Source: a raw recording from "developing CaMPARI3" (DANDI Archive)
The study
CaMPARI is a fluorescent calcium sensor that violet light converts permanently from green to red while calcium is high. Its fluorescence also dims reversibly on binding calcium, opposite in sign to GCaMP. The authors expressed CaMPARI1 and candidate variants in mice with viral vectors and compared them by two-photon imaging of the living visual cortex.

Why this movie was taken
It is one of many recordings made to compare variants. Mouse phpV15-3 (age listed as P60) received CaMPARI1 variant 15 by retro-orbital injection of a PHP.N-capsid virus. Imaging was at 950 nm, about 160 µm deep, during visual stimulation of unrecorded type and timing. Left: fluorescence (darker when calcium rises). Right: same area, dimming below each pixel's 85th percentile in this clip, in noise units (whiter means more dimming). The clip covers 0 to 59.6 s in 150 frames 0.4 s apart, each averaging 12 raw frames, with smoothing in space and time. It is a 172 x 172 pixel crop of a 512 x 512 field, enlarged 2-fold; scale not recorded. Crop and excerpt were chosen using the authors' traces, so are not a random sample. Motion and bleaching are uncorrected; faint flickering mottle on the right is noise, and movement, bleaching, stray light or vessel shadows can also show.

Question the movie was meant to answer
Does this variant's fluorescence change in the living cortex during visual stimulation, and if so where, when and for how long?

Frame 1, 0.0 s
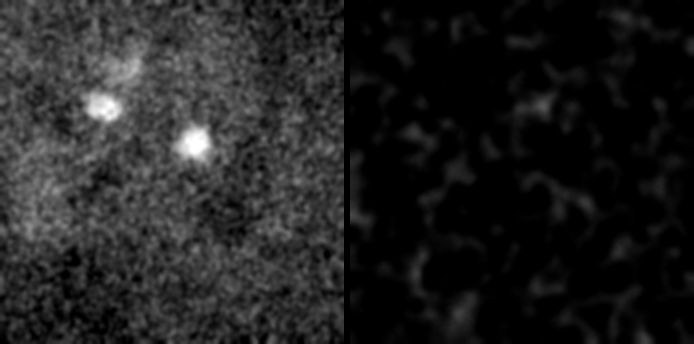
Cortical cells in the superficial visual cortex, probably layer 2/3 neurons at this depth, have been made to express CaMPARI1 variant 15 from a virus delivered through the blood. Two cell bodies shine well above their surroundings, a fainter one lies beside one of them, and the dim haze between them probably comes from neuropil and out-of-focus cells. So few bright cells suggests sparse or uneven expression, although a cell at high calcium would also look dim with this sensor.

When visual input drives such a neuron to spike, voltage-gated channels admit calcium. In CaMPARI, calcium-bound calmodulin grips its partner peptide and alters the fluorophore's surroundings, dimming the protein until calcium is pumped out or sequestered. Activity should therefore appear as a reversible darkening confined to a cell, its duration set by spiking, calcium clearance and the sensor's unbinding. Permanent photoconversion needs violet light, and none is mentioned here.

At the start, both bright cells sit near their resting fluorescence for this clip: the dimming map shows only weak mottle, with no cell-shaped signal over either one. That fits low calcium, but it cannot show that they are silent, since single spikes may fall below the noise and the stimulus timing is unknown.

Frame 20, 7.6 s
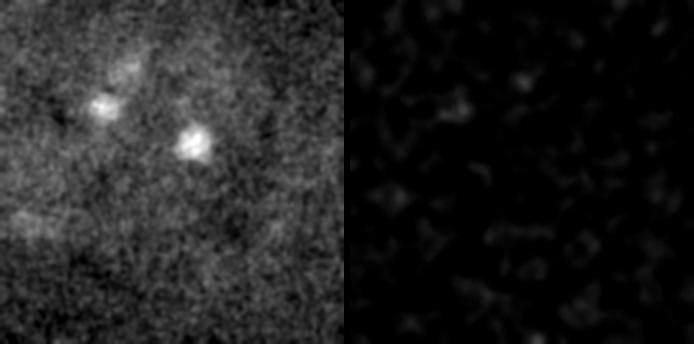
For the first five seconds both bright cells stay near their resting fluorescence. The dimming map is almost empty around 4 to 5 s, so the sensor gives no sign of a sustained calcium rise in either one.

From about 5 s the bright cell beside the faint one departs from rest. By 7.6 s its soma has lost about a quarter of its brightness above the surrounding tissue, falling gradually over two and a half seconds, while the other bright cell dips only briefly and then holds its level. A slow, one-sided fall like this would fit calcium entering during spiking and binding the sensor in that neuron alone. Bleaching should affect both cells, and the sideways movement here is far too small to remove so much signal; a local change of focus is harder to exclude.

The map shows only a weak, uneven patch over the soma, hardly stronger than another over tissue without a bright cell, because it ignores small falls from baseline. I would call this a probable onset of a modest calcium rise. Growth into a soma-shaped signal would support it.

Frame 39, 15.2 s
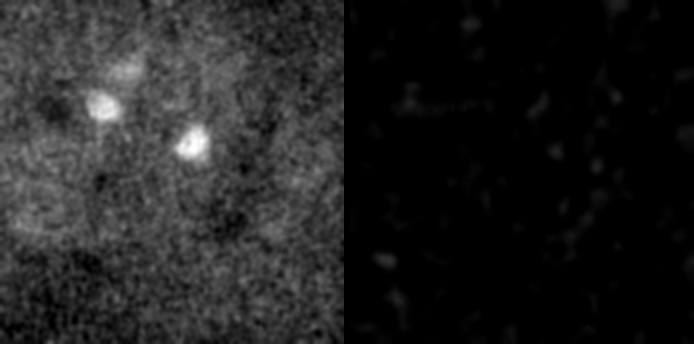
The bright neuron beside the faint one goes through a calcium rise in two steps, probably because spiking eases and then resumes before calcium is cleared. Its soma dims until about 8 s, partly recovers by 9.2 to 9.6 s, then dims further to a maximum near 11.6 s, when it has lost roughly a third of its brightness above the surroundings. Dimming weakens by 14 s and has left the map by 15.2 s, although the soma is still a little below its early brightness. Near-recovery argues against bleaching, and a rise and fall of this length fits repeated spiking rather than a single spike.

The second bright neuron also dims, by about a tenth and mainly from 10 to 13.5 s, overlapping the second step. The two may therefore have shared some visual or network drive. The surrounding tissue dims slightly around 11 s, so part of this could be a shared brightness or focus change. Sideways movement of the tissue is too small to produce either cell's fall. Without stimulus timing, I cannot call it a visual response.

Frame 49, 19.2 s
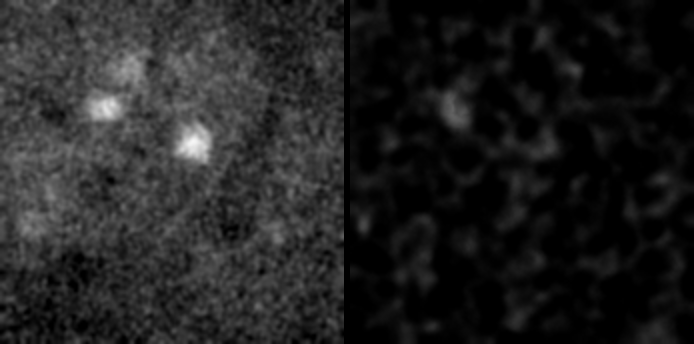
The neuron beside the faint cell is probably starting a second calcium rise. Between 15.2 and 18.4 s its soma first completes its recovery, reaching its early brightness again by about 18 s, so the earlier episode left no lasting loss of signal. The other bright neuron stays near rest. Between 18.4 and 19.2 s the first neuron's soma then loses over a quarter of its brightness above the surroundings, and a patch of dimming appears over most of it. Renewed spiking that admits calcium faster than pumps remove it would do this, and the onset is quicker than the gradual one before.

The second bright neuron follows, with a fall a little under half as large, and the surrounding tissue dims weakly at the same moment. Shared drive to neurons and neuropil is possible, but so is a brief brightness or focus change, and a uniform drop would register most strongly over bright cells. The unequal falls mean that a uniform drop alone is an unlikely explanation for the first cell. Whether its dimming persists as the background settles will decide.

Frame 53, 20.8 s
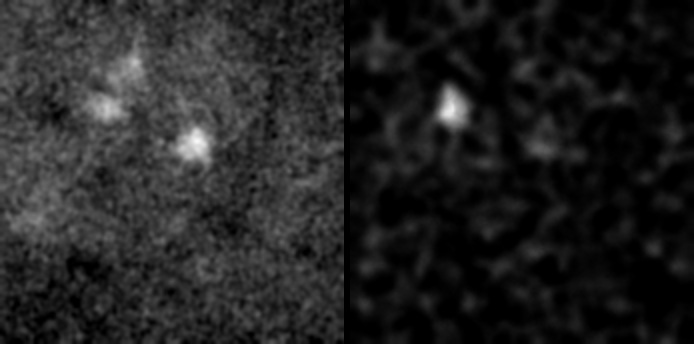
The neuron beside the faint cell is now in a clear second calcium rise, probably because continued spiking brings calcium in faster than it is removed. Its dimming strengthens quickly by 19.6 s and roughly holds until 20.4 s, when the soma is visibly duller. The signal persists while the background quiets around 20.0 s, so a general brightness drop no longer explains the onset I left open at 19.2 s. The further climb at 20.8 s is different: the whole field dims at that moment, and allowing for this leaves the soma's own signal nearly level. It is not evidence for a second burst.

The other bright neuron also dims, by a smaller fraction than the first, and the faint neighbour dips briefly around 20 s without a lasting signal. Unequal drive from the same stimulus or network event would fit, though differing sensor levels could also scale responses. The dimming fills the first soma, and sideways movement is too small to cause it. Calcium is the best explanation for that cell, while shared focus or brightness changes may account for some of the second cell's fall.

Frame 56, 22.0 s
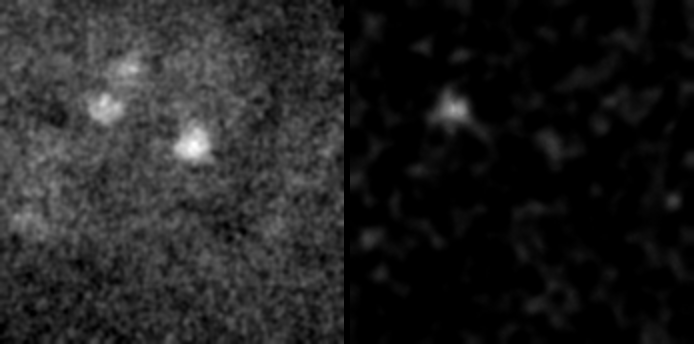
The neuron beside the faint cell passes the peak of its second calcium rise and begins to recover, probably because its spiking has slowed and calcium is now removed faster than it enters. Its dimming is greatest at 21.2 s, when the soma has lost nearly half of its brightness above the surroundings, then eases at 21.6 s and falls clearly by 22.0 s as the soma brightens. A substantial signal remains over the soma, so calcium or bound sensor has not yet returned to rest.

The extra dimming at 20.8 to 21.2 s coincides with a dip across the whole field and reverses with it, so the exact peak time and the speed of this first recovery are exaggerated. The soma-wide dimming itself is much larger than that dip, and sideways tissue movement is too small to matter. The other bright neuron falls and recovers in step, by roughly 15 percent at most, which mixes the shared dip with a possible weak calcium rise of its own. Faint streaks beneath the active soma could be dendrites, but barely exceed the mottle.

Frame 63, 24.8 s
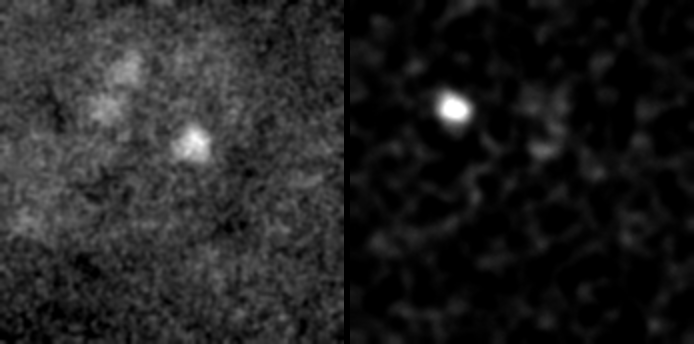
The neuron beside the faint cell is now in a third calcium rise, the strongest so far, and movement cannot account for it. It starts before the second has cleared: at 22.4 to 22.8 s the soma has regained less than half of what it lost, leaving clear residual dimming. From 23.2 s the dimming grows again, is clearly soma-shaped by 24.0 s and climbs steeply through 24.8 s, when the cell body is hardly brighter than its faint neighbour and has lost well over half of its brightness above the surroundings. A train of spikes, each adding calcium before the last is cleared, would probably build up this way, though time-smoothing and sensor kinetics also shape the climb.

The other bright neuron loses only about a tenth, as weak and uneven dimming, and the faint neighbour shows no matching signal. General dimming or bleaching therefore cannot explain the change, although a weak shared drive to the second neuron is possible. The streaks I suggested as dendrites do not return as the soma signal grows, so they were probably noise. Visual drive is plausible but untested without stimulus timing.

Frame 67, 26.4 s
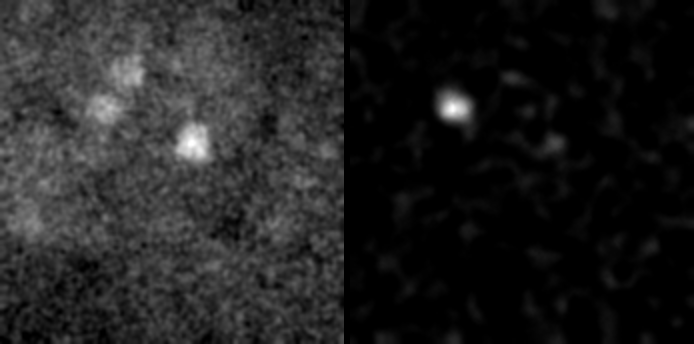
The neuron beside the faint cell passes the peak of its third calcium rise and starts to recover, probably because spiking has slowed and pumps and buffers are now outpacing calcium entry. Although the dimming map saturates over the soma, the fluorescence itself does not, and it is lowest at 24.8 to 25.2 s, about 60 percent below rest when measured above the surroundings. It rises from 25.6 s and more clearly by 26.4 s. This turn argues against bleaching, though most of the lost signal is still missing. That residue could reflect calcium left after a larger load, slow unbinding from the sensor, or some continued spiking; calcium unbinding is slow in the parent CaMPARI1 (PMC6202339).

The dimming stays centred on the same soma. The other bright neuron remains about a tenth below its own resting level, with patchy dimming, even as the background brightens towards normal. A weak shared calcium rise would fit better than a general brightness drop, though a local focus change is not excluded. It is far smaller than the first soma's change.

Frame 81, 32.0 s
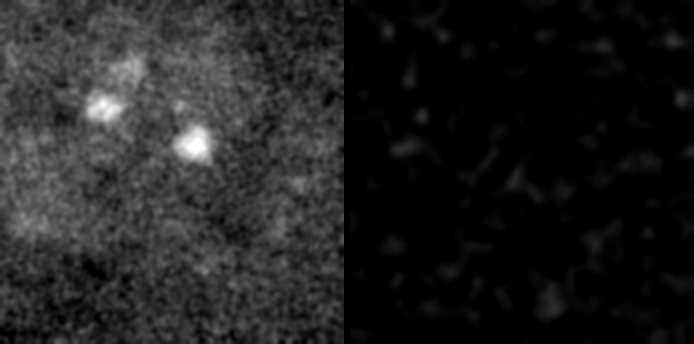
The neuron beside the faint cell recovers from most of its third calcium rise, probably because spiking has stopped or become too sparse to outpace calcium removal. The recovery is not smooth: the soma's brightness is flat from 26.4 to 27.2 s, then rises clearly by 28.4 s, and its dimming has nearly left the map by 29.2 s. Continued spiking could explain that pause, which sideways movement is too small to mimic. The main episode therefore lasted about six seconds, with most of the final clearance taking about two.

Recovery then stalls. From 29.6 to about 31.6 s the soma sits roughly a fifth below its earlier resting brightness above the surroundings, and it is only beginning to rise again by 32.0 s. Slow unbinding or sparse continuing spikes could hold it there; lasting loss of signal cannot yet be excluded.

The other bright neuron, weakly dimmed since about 24 s, dims again over part of its soma at 26.8 to 27.2 s while the background is near normal, and has recovered by 28.8 s. Its timing with the first neuron suggests a small response of its own, but its uneven shape leaves a focus change possible.

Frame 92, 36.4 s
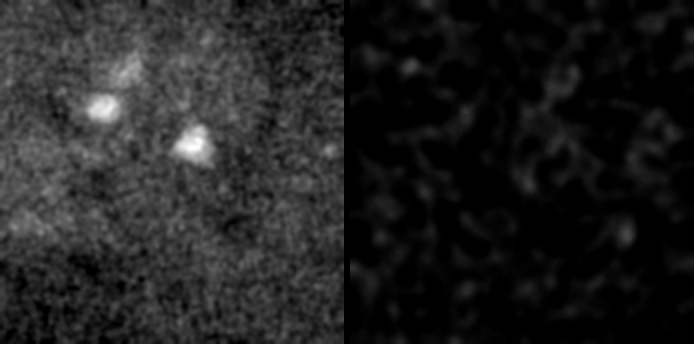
The neuron beside the faint cell completes its recovery and then rests, probably because it is spiking too little to raise calcium detectably. Its soma brightens from 32 s and by 33 to 34.4 s is as bright as at any time earlier, so even the largest calcium rise left no permanent loss of signal. This supports reversible calcium binding over bleaching, and shows that the last part of the recovery took several seconds. The three episodes so far began at uneven intervals, which would fit a neuron driven only by certain stimuli or by changing network state, but without stimulus timing I cannot separate these.

From 34.8 s both bright somata dim slightly together, and by 36.4 s weak dimming spreads as a patchy network through the tissue, partly around the second bright neuron. It fills neither soma and is no stronger over the cells than elsewhere. Shared neuropil activity is possible, but a slight focus shift or brightness drop is at least as likely, so I do not count it as a response.

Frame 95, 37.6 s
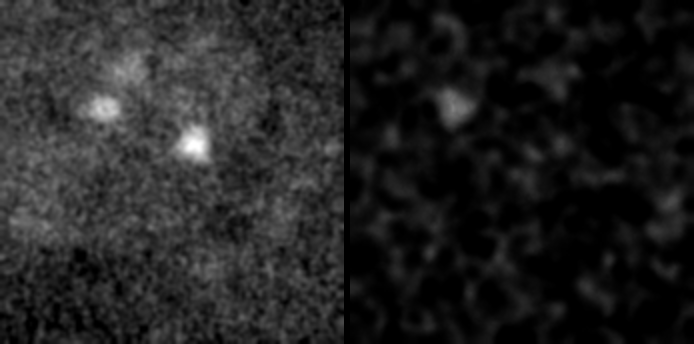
The neuron beside the faint cell is beginning a fourth calcium rise, probably because renewed spiking is admitting calcium faster than pumps remove it. After more than seven seconds without soma-shaped dimming, a weak, uneven signal appears over part of its soma at 36.8 s, takes on a soma-like shape by 37.2 s and strengthens at 37.6 s as the cell body dulls. So far this is well below the third episode, and its peak may not have been reached.

The other bright neuron holds its level through this second, with no soma-shaped dimming, so a general brightness drop or bleaching cannot explain the change, even though the background dims too. This also supports not counting the diffuse dimming at 36.4 s as a response in that cell. The faint neighbour also fades slightly, so a small focus change may contribute. Still, dimming has recurred selectively in one soma, which fits repeated activation of that neuron, whether visual or spontaneous.

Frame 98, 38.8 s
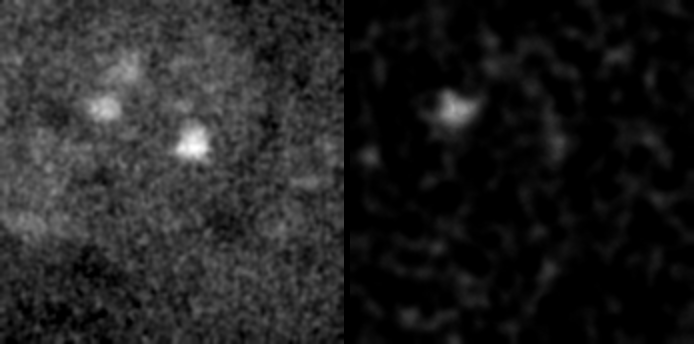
The neuron beside the faint cell carries its fourth calcium rise to what looks like a peak, probably as calcium entry during spiking comes roughly into balance with removal. Its dimming grows through 38.0 s, is strongest around 38.4 s and eases slightly by 38.8 s, while its cell body stays dull. That last drop is too small to call recovery. The climb takes about two seconds from the first weak dimming and remains below the third episode, which would fit fewer or slower spikes, though sensor dimming is not a spike count.

Background dimming weakens as the soma signal strengthens, which favours calcium over a shared brightness drop. The other bright neuron shows only a weak streak along one side. The faint neighbour dims more than at any earlier moment, around 38.0 s, and begins to recover by 38.8 s. Such a dip is only just distinguishable from mottle and could be a small calcium rise shared with its neighbour or part of the field-wide dimming. A faint trail beneath the active soma around 38.4 s could be a dendrite, but it barely exceeds the mottle, and similar streaks did not hold up earlier.

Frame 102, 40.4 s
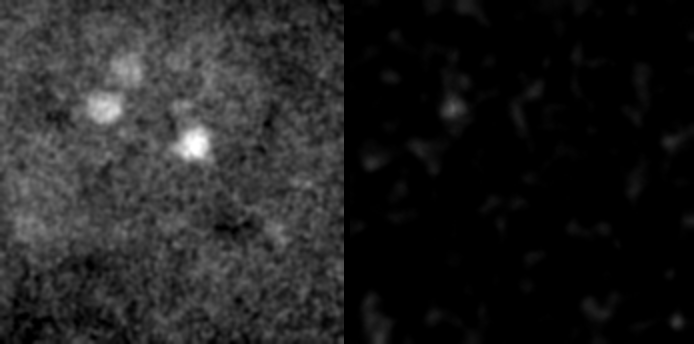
The neuron beside the faint cell is now recovering from its fourth calcium rise, probably because spiking has slowed or stopped and pumps and buffers are removing calcium faster than it enters. Its dimming declines steadily from 38.8 s and shrinks on the map to a weak spot near the centre of the soma by 40.4 s, while the cell body brightens. The small drop at 38.8 s was therefore the start of recovery. Unlike the third episode, this decline shows no obvious pause, as expected if little further spiking interrupted clearance.

The recovery is much less complete than the shrinking spot suggests, because the map plays down small falls. At 40.4 s the soma has regained only about a third of the brightness it lost since its rest at 34 s, so calcium or bound sensor is still well above rest. Background dimming has already faded, so a shared brightness drop does not hold the soma down. The other bright neuron stays bright; a thin streak along its side extends beyond the soma, then breaks up, which fits noise better than a somatic response. The possible dendrite beneath the active soma has not persisted.

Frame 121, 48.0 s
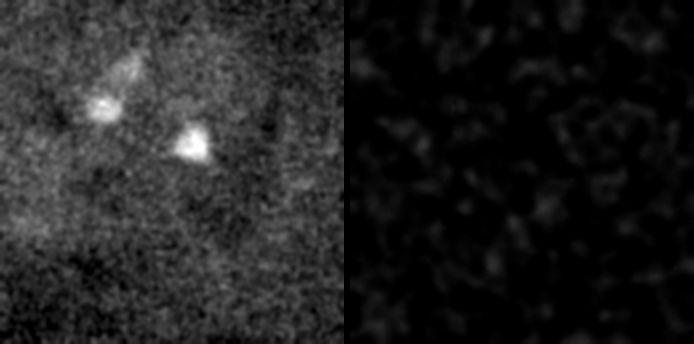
The neuron beside the faint cell recovers most of the way from the fourth calcium rise, is briefly interrupted, and then settles below its earlier rest. Dimming over its soma is almost gone at 41.2 s, but returns weakly from 41.6 s, covers much of the soma around 42.4 s and fades over the next second or so. A few renewed spikes before calcium had cleared would explain it; the background dims only a little later and the other bright neuron follows less, so a shared drop explains it poorly.

From about 45 to 48 s the soma is steady, with no soma-shaped dimming on the map, yet it remains about 15 percent below its brightness at 34 s, measured above the surroundings. The other bright neuron is fully bright, so illumination has not fallen. Sparse continuing spikes, slow unbinding of calcium from the sensor, or a change confined to this cell such as bleaching or focus could all hold it there. Unlike the third episode, the fourth has not been followed by full recovery.

The steady seconds since could be a gap between stimuli or a lull in spontaneous activity. Weak dimming scattered through the tissue comes and goes, and reads as noise.

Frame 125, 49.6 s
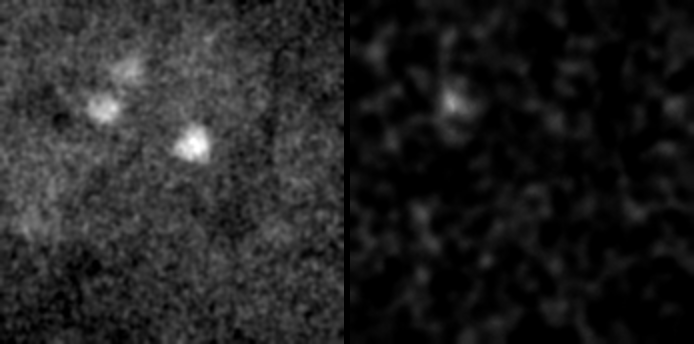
The neuron beside the faint cell may be starting a fifth calcium rise, probably because renewed spiking is admitting calcium again after about four to five quiet seconds. Dimming first appears at 48.8 s as a weak rim along one side of its soma, becomes a brighter crescent by 49.2 s, and by 49.6 s reaches into the cell body, strongest in its upper part, as the soma dulls slightly.

The rim-first pattern needs caution. It belongs to a straight, narrow streak that runs well beyond the soma past the faint neighbour, through tissue with no bright structure. Sideways movement is too small to make it; it could be a dendrite dimming with its soma, or noise. The spread into the soma fits calcium better, and the other bright neuron stays bright with no matching signal. Background dimming rises only mildly.

If real, this onset follows the fourth by about 12 to 13 s, close to the gap between the third and fourth. That could reflect a repeating stimulus, but the weak dip around 42 s falls in between, and chance or spontaneous activity is equally possible.

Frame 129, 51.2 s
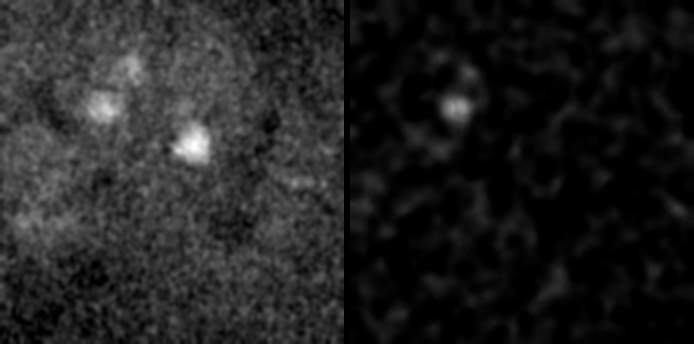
The neuron beside the faint cell is now in a fifth calcium rise, probably because continued spiking is keeping calcium entry roughly level with removal. Its dimming, patchy and strongest in the upper soma at 50.0 s, becomes compact and fills the cell body by 50.4 s, then stays nearly level through 51.2 s while the soma remains dull. That confirms the onset I left open at 49.6 s, although a small shift may still have shaped its first rim. The plateau is well below the third episode, which would fit sparser spiking, but the sensor cannot give a spike count.

The background quiets as the soma signal consolidates and the other bright neuron shows no matching dimming, so a general brightness drop is unlikely.

The faint neighbour gains a weak arc of dimming that becomes a spot along one side by 51.2 s. Because that cell also looks narrower, movement explains this at least as well as calcium shared between the two cells.

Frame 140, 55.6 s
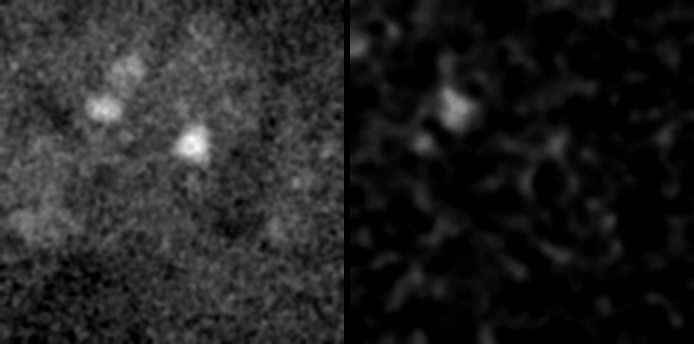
The neuron beside the faint cell clears much of its fifth calcium rise and soon begins a sixth, probably as spiking first lapses and then resumes. Its dimming weakens by 52.0 s and is almost gone from the map by 53.2 s, so the fifth episode lasted about four seconds, but the soma has by then regained only the slightly lowered level it held before that episode, at best. After this brief pause a small patch reappears around 54.0 s, becomes cup-shaped by 54.8 s and covers most of the cell body by 55.6 s as it dulls. Calcium or bound sensor left from the fifth rise may add to the new entry.

Onsets about five seconds apart recall the second and third episodes, and weaken my suggestion of a regular 12 to 13 s repeat.

Background dimming rises too, and the other bright neuron falls by about five percent by 55.6 s, so part of the early change may be shared. A streak leaving the active soma lasts from 54.4 to 55.6 s and lies where one appeared at the fifth onset. That recurrence makes a dendrite more plausible, though the streak is only slightly above the mottle. The separate spot nearby is not secure.

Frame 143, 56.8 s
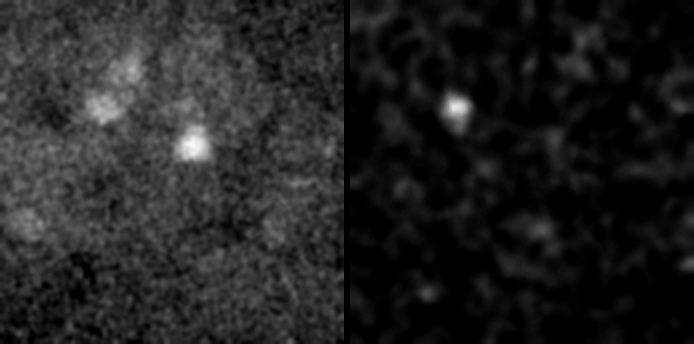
The neuron beside the faint cell carries its sixth calcium rise higher, probably because spiking continues and calcium still enters faster than pumps and buffers remove it. Its dimming changes little in strength from 55.6 to 56.0 s while narrowing, then brightens in the upper soma at 56.4 s and is strongest at 56.8 s, when the cell body is visibly duller. The pause followed by a renewed climb could mean extra spikes added to an unfinished rise, though noise and time-smoothing could also shape it. The peak may not have been reached.

The signal becomes more compact as it strengthens. The other bright neuron dims too, most at 56.0 s, by several percent of its fluorescence, and partly recovers by 56.8 s while the first neuron is still dimming. The background changes little over this second, so a general brightness drop cannot explain the first neuron's climb. A weak shared drive or a small focus change could both explain the second neuron's dip. The possible dendrite fades as the soma signal grows, and the separate spot is gone by 56.0 s, so the dendrite stays uncertain and the spot was probably noise.

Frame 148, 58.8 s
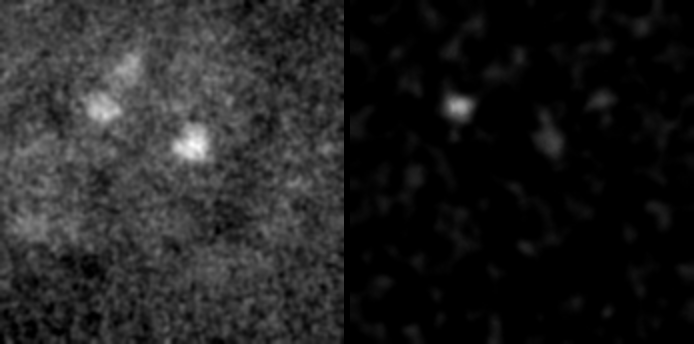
The neuron beside the faint cell passes the peak of its sixth calcium rise and begins to recover, probably because spiking has slowed and removal now exceeds calcium entry. Its dimming is greatest at about 57.2 to 57.6 s, when the soma has lost about half of its resting brightness above the surroundings, stays high through 58.0 s, then weakens and shrinks by 58.8 s as the soma brightens. The rise took about three seconds, and the remaining signal shows that calcium or bound sensor has not returned to rest.

The other bright neuron probably has a small calcium rise of its own. A weak patch at 57.2 s spreads over more of its soma by 57.6 to 58.0 s, when the cell is about a tenth below rest, and persists through 58.8 s while the background quiets. It has dimmed weakly during most of the first neuron's earlier episodes as well, though not clearly in the fourth and fifth, so shared visual or network drive is plausible. The tissue drifts sideways slightly here, but too little to cause the fall; a change of focus remains possible.

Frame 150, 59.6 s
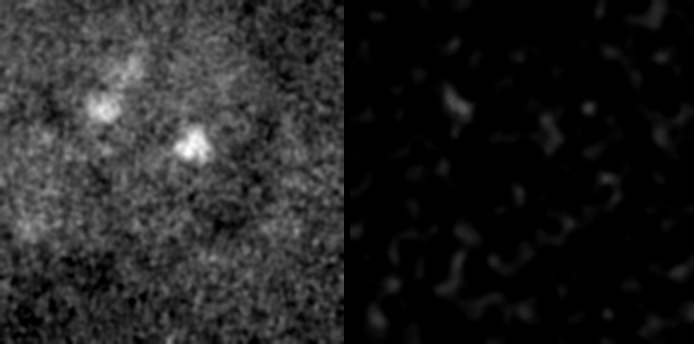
The neuron beside the faint cell is part-way through recovery from its sixth calcium rise, probably because little spiking now opposes the pumps and buffers. Its dimming falls through 59.2 s to a weak slanting band across the soma at 59.6 s, while the cell body brightens. The band understates what remains: the soma has regained most of the fall since 53 s, but is still about 30 percent below its best resting brightness above the surroundings. The episode has lasted over five seconds, and the clip ends before full recovery.

The other bright neuron's patch fades and thins to a ragged strip as its soma brightens again, in step with the first neuron. That fits a slight calcium rise ending now, though a focus change settling would look similar.

Over the minute, variant 15 reports repeated calcium rises of several seconds in one neuron, most securely the third, and probably much weaker ones in a second. The rises are reversible, although the first neuron does not regain full brightness after the fourth. Without stimulus timing, visual drive and spontaneous activity cannot be separated.

